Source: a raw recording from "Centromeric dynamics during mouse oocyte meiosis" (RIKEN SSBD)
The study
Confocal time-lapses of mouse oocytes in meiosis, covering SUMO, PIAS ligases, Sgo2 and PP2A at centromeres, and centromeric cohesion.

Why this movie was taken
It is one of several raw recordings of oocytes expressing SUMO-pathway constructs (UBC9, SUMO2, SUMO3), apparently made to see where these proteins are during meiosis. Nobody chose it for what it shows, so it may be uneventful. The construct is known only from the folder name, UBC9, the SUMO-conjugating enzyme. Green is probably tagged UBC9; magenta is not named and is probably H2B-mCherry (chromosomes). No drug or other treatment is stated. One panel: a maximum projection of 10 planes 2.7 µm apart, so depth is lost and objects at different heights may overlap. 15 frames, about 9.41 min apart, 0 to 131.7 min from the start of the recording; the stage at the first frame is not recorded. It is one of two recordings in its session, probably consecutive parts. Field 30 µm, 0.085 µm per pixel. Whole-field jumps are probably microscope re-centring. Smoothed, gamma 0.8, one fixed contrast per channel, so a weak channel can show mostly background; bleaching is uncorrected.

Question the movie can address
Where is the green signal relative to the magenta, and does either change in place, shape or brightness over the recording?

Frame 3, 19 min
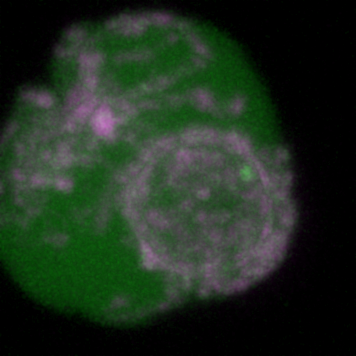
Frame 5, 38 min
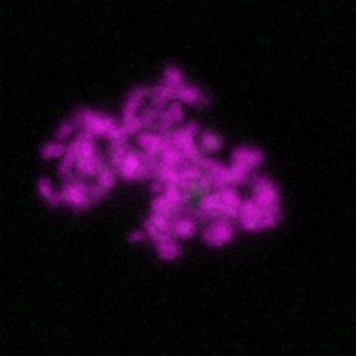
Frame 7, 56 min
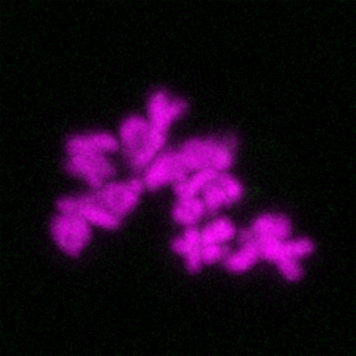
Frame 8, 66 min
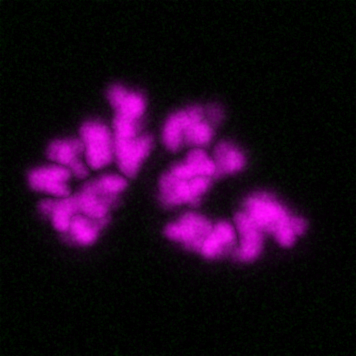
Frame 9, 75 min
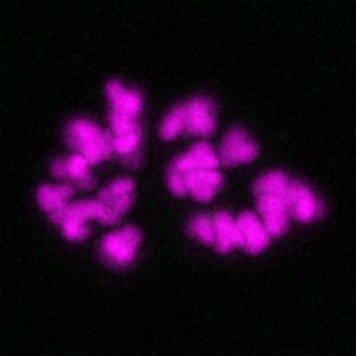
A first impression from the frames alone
A chromosome-associated UBC9 fraction outlasts loss of the soluble pool, then fades as H2B brightens. Seen: after the nucleoplasmic pool disperses by 28 min, UBC9 still outlines chromatin several times above cytoplasm; per the notes it halves by 38 min and again by 47 min. H2B brightens over the same time, so spillover cannot explain the early signal: it should have risen. Inference: UBC9 is retained by substrates or SUMO chains on chromatin and leaves as chromosomes compact, which may mark a brief window of chromosomal SUMO conjugation at meiotic entry. Bleaching may contribute.

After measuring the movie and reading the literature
Tagged UBC9 fades quickly from egg chromosomes
In 2 of 2 mouse egg cells filmed as the nucleus broke open, some of the SUMO-attaching enzyme UBC9 stayed on the chromosomes and fell to about a third or less within 20 minutes, sooner than SUMO3 or SUMO2 in one sister recording each; why it leaves was not tested.

First, what is missing: no matched illumination record, no inert nuclear protein, no mutants and no FRAP. The loss is measured; its cause is not.

A fully grown mouse oocyte concentrates SUMO enzymes in its nucleus. When the envelope breaks, the soluble part is diluted into the egg and whatever is held on chromatin becomes visible. In this movie, between 19 and 28 min the nuclear pool of tagged UBC9 disperses and leaves a dim signal shaped like the chromosomes. It follows H2B in fine detail (r 0.69 at 28 min, 0.67 at 38 min; shifted controls near zero) and its excess falls 1, 0.58, 0.31, 0.30 from 28 to 56 min. The second oocyte gives 1, 0.68, 0.31, 0.22, so this is 2 of 2. Maximum projection does not explain it: over the first three post-breakdown frames summed H2B is constant while summed green falls to 0.23. Spillover can explain at most about 7% of the first value. There is an unexplained stall from 47 to 56 min, with a jump in background.

Bleaching was the open question, and the sister movies help without closing it. Over the same two scans green per H2B falls to 0.23 and 0.24 for UBC9, but only to 0.80 for SUMO3 and 0.81 for SUMO2. Half-times are 8.5–13.4 min for UBC9, 25–35 min for SUMO3 and 35–66 min for SUMO2, across every measure used. Against this, SUMO2 in the densest chromatin drops to 0.69 in one scan, both SUMO pools decline per H2B from the start, each SUMO is one oocyte, and breakdown is timed only to 9.4 min. Total green before breakdown is stable, though import could hide bleaching. I put release as the main cause at 70%.

Mechanism is weaker still. UBC9 was already on chromatin before breakdown, so this is a remnant and not fresh loading. If SUMO chains held it, it should not leave well before SUMO2/3; other partners or altered UBC9 fit as well, and non-specific stickiness is not excluded. A link to compaction is only timing, and no conjugation was measured.

The record has no text. The file name points to Figure S1C, so the source probably shows UBC9 localisation, but the paper was not found. The nearest paper opened, PMC9194678, shows SUMO gathering round mouse oocyte chromosomes; in worm oocytes UBC-9 leaves ring complexes before SUMO at anaphase (PMC6138424). What remains new is a live time course for UBC9 in two oocytes, and a suggested order that needs both proteins imaged in one cell.

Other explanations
1. Photobleaching of a trapped pool (0.2 as main cause; a minor share is likely). For: steady fall once resupply ends; SUMO pools also decline per H2B from the start. Against: stable before breakdown; far slower SUMO losses over equal numbers of scans; background green rises 1.3→3.4. Not excluded if UBC9 laser power or tag differs.
2. Late escape of soluble UBC9 from a part-open nucleus (about 0.1 as main cause; may add to the 28-min value). Against: fine match to H2B at 28 and 38 min.
3. H2B spillover (<0.02 for frames 4–5; may make the late tail). Against: the channels move in opposite directions.
4. Maximum projection, focus or drift (<0.05). Compaction in a maximum projection would brighten green as it does H2B, and summed H2B is constant while green drops fourfold.
5. Non-specific stickiness of an overexpressed tagged protein (about 0.25 as the reason for retention; compatible with real release). No inert control.

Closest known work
Nearest: PMC9194678, opened (passages): mouse oocytes, fixed; SUMO on peri-centromeric heterochromatin before maturation and gathering round chromosomes after resumption; Ubc9 in nuclear speckles when transcription is blocked. Same cell and pathway; no Ubc9 time course through breakdown in the passages seen. Left as new: the live time course of tagged UBC9 leaving chromatin after breakdown, n=2.
PMC6138424, opened (passages): C. elegans oocytes; UBC-9 and GEI-17 leave ring complexes in early anaphase while SUMO persists there. Same order of departure; other stage, structure and species.
PMC4268692, opened (passages): C. elegans embryos; mCherry-SUMO is released at envelope breakdown then rises on chromatin by metaphase; UBC-9 antibody marks DNA and envelope. Differs: SUMO rises, mitosis.
PMC4616058, opened (passages): mouse oocyte SUMO-2/3 at centromeres, SUMO-1 on spindle; no UBC9 dynamics seen.
PMC8206635, opened (passages): review; Ubc9 and oocyte maturation; no kinetics seen.
PMC13484688, only abstract available: UBC9 K14 auto-sumoylation in meiotic prophase.
PMC8823707, opened: prophase chromatin proteomics; no match for SUMO, UBE2I or PIAS.

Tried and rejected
SUMO2/3 as strictly flat after breakdown: rejected, true only for mean excess, not per H2B or in dense chromatin. Compaction expelling bound protein: neither shown nor excluded; SUMO2 mean excess holds while chromatin area shrinks, but its dense-chromatin signal falls. Spillover: rejected for early frames. Long UBC9 movies as tests of the fade: rejected, they start after breakdown with separate contrast; L26 starts with patchy chromosome signal, ratio 2.1 falling to 1.3 by frame 31, and L28 with weaker, 1.37; neither is a clean test. Later return to chromosomes: excess rises around frames 77–91 in L28, weakly in L26; stage and spillover not controlled, so not claimed. The timing script failed on SUMO2, which never reached 25%; redone in a check. Searches for a mouse oocyte UBC9 time course found none.

